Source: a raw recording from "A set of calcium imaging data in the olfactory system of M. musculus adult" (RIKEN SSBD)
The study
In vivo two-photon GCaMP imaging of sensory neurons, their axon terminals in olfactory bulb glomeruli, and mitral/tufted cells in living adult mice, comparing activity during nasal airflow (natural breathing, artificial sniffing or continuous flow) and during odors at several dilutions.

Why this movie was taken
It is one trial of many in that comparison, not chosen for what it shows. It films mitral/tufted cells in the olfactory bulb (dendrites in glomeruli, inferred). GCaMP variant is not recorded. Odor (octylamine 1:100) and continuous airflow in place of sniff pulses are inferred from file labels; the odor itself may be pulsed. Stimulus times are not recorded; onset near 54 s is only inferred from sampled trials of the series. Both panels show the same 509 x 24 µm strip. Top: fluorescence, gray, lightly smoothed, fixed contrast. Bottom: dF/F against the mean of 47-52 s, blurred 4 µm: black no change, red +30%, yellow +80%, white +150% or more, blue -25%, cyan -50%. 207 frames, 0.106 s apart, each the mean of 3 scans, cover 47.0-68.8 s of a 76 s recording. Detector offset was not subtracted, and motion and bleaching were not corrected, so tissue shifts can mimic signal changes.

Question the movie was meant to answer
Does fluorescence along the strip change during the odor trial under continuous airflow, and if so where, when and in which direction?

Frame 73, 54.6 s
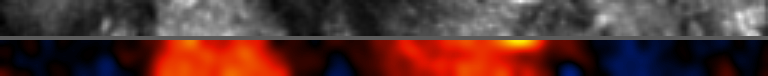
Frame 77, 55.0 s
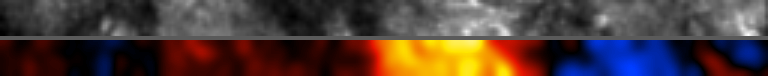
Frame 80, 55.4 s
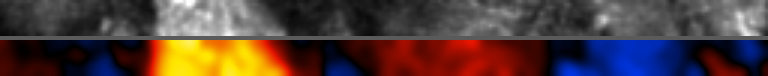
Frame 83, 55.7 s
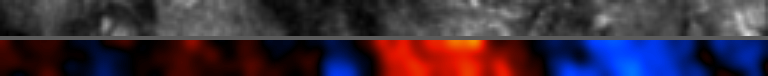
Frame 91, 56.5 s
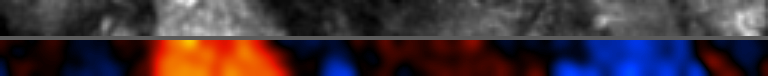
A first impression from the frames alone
Two glomerular territories share an odor onset, then one follows the 0.6 s drive and the other bursts on its own schedule. Seen: both rise at 54.6 s. The first then fires ten bursts about 0.6 s apart, while the second peaks at 54.8-54.9, 57.7, 58.1, 59.2 and 60.9-61.0 s, alone or overlapping, and is silent at 60.0 s. Its burst times differ in the repeat trial. The same zone already had small rises of 9-14% before odor. Inference: an intrinsically bursting glomerular network, perhaps through external tufted cells, is switched into a stronger bursting mode and escapes entrainment. In slices, external tufted cells can burst rhythmically and synchronise their glomerulus (established knowledge). Slow, irregular sensory input is the main alternative.

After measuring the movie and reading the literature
One smell unit keeps beat, its neighbour doesn't
In a living mouse, one patch of the olfactory bulb answered all 10 odor-period pulses about 0.6 s apart in each of four trials, while a patch about 140 µm away shared the first response and then burst irregularly, with a burst in only 4 to 6 of the 10 cycles; the cause is untested.

What cannot be tested comes first. There is no sensory-terminal recording of this glomerulus, no stimulus or breathing trace, and four trials in all. The cause of what follows is therefore open.

What is seen is clear. Two patches of the olfactory bulb, presumably glomeruli, respond to octylamine within 0.1 s of each other. The first then answers every cycle of a 0.6 s rhythm: 10 of 10 in each of four trials. Under continuous airflow that rhythm starts only with the odor, so the odor was probably pulsed (inference). The second patch, after a larger onset, bursts in only 5, 6, 4 and 5 of 10 cycles. In the main trial its bursts fall at 55.6, 56.1, 57.3, 57.7, 58.1, 59.2 and 61.0 s, with near silence around 60 s. Variance at the drive period is 0.1%, against 92% in its neighbour. An added rhythm of amplitude 0.20 would always have been found, one of 0.10 never; strong locking is excluded, weak locking is not.

Bursts fill the patch coherently and occur at different times in the repeat (r=0.29; neighbour 0.91). Sub-pixel shifts do not explain them. Each frame averages three scans over 0.106 s; that blurs fast events but cannot create second-long gaps or burst-to-burst irregularity. The thin strip shows part of each structure, and the movie omits the last 7 s.

The reader's explanation is partly supported. Under periodic airflow the patch shows weak locking (21-28% of variance during odor), so it does not wholly escape the rhythm. My first reading, that pulsed airflow paces it but odor pulses do not, weakens on checking: the second continuous trial has as much locked amplitude (0.143) as the periodic ones (0.149, 0.111), and pre-odor locking is close to that of dim gaps between structures, so may be scattered light. Event phases hint at a difference, with p from 0.02 to 0.43 by threshold.

Bursting returns after a quiet second when odor pulses end, which fits a self-exciting network or lingering odor. I put local shaping of burst timing at about 45% and slow or irregular sensory input at about 40%. External tufted cells, spontaneous bursters in slices, are an untested candidate.

The nearest opened paper, PMC7378796, shows that locking differs between glomeruli during natural breathing. What is left is one contrasting pair, in one field, seen in four trials. The likely source, Iwata et al. 2017, could not be opened and may plot these traces. Terminal imaging of this glomerulus, with many repeats in both airflow modes, would decide.

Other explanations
1. Slow or irregular sensory input (adapting or saturated receptors, lingering octylamine). FOR: very large first response, then decline; late rises in other zones. AGAINST (inference): converging axons should average out trial-specific bursts. Needs terminal imaging; not run. About 0.4.
2. Lateral or centrifugal control, or brain-state fluctuation. FOR: variable between trials. AGAINST: after removing the cycle mean, correlation with other zones is small and inconsistent in sign (-0.40 to 0.40), apart from the territory's own edge (0.38-0.90). About 0.1.
3. The animal's own breathing. No trace exists, so untested; intervals look too irregular for regular anesthetized breathing (inference; anesthesia is not recorded). Below 0.05.
4. Motion, focus or bleed-through as the source of the bursts: contradicted by sub-pixel shifts and by the lack of first-territory rhythm in the second in the main movie. Below 0.03. Bleed-through is, however, a serious rival for the weak locking before odor in periodic trials: absolute amplitude there (7-11 x0.001) is close to that of the dim gap and edge regions (6-8 x0.001).

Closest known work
Nearest opened: PMC7378796. Same: locking to the sniff rhythm is common but not universal (90.2% of sensory-terminal glomeruli in anesthetized mice, 64.6% in awake, by inhalation-triggered average). Differs: natural breathing. Left as new: one territory that shares a strong odor onset with a faithful neighbour, then skips cycles in 4 of 4 trials.
PMC8127944 (opened): mitral/tufted glomeruli track fluctuating odor to different degrees and the strongest responders track best. Differs: awake, wide-field, plumes; here the territory with the larger onset tracks worse, one example.
PMC3432043 (opened): mitral/tufted cells without synchronized discharge lack respiratory membrane oscillation; intrinsic components may shape it. Differs: single cells, rat.
PMC8664379 (opened): slice paper citing spontaneous spike bursts of external tufted cells. Differs: slices.
PMC3610170 (opened): irregular awake mitral/tufted activity was well predicted by sniffs. Differs: here the neighbour is regular.
PMC13330860 and PMC10904487 (opened): only a citation of the source; no match.
PMC6793566 and PMC6729710 (Hayar 2004a,b; tried, not in open collection): the title of the first says external tufted cells burst at theta frequency and are entrained by patterned input.
PMC9145234: tried, not available.

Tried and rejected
Measurements against my reading or limiting it:
- Oca_2 has a locked amplitude of 0.143, the same as the periodic trials; main has 0.016. So the airflow contrast in my first draft is not shown.
- Pre-odor locking in periodic trials (27%, 46% of variance) is near gap level in absolute terms and is not event-phase locked at threshold 0.25 (R=0.28, n=5, p=0.69), though it is at 0.15 (R=0.58, n=18, p=0.002).
- Removing zero-lag first-territory and C-territory (x610-680) signals leaves 0.1%, 0.4-4% and 11-15% of variance in periodic pre, odor and post windows. These differently phased regressors can also remove true locking, so the test does not decide. Odor and post-odor amplitudes in the territory's right third (15-22 x0.001) do exceed gaps (3-9 x0.001) and lag A1, which favors some real locking.
- The event-phase test gave p about 0.03 after odor in continuous trials, with no visible pulses, so values near 0.03 are not trustworthy.
- No intrinsic period in continuous trials.
- Rejected: motion, saturation, repeated frames as the source.
- Not testable: whether pre-odor fluctuation predicts odor-period irregularity.
- A check was empty.

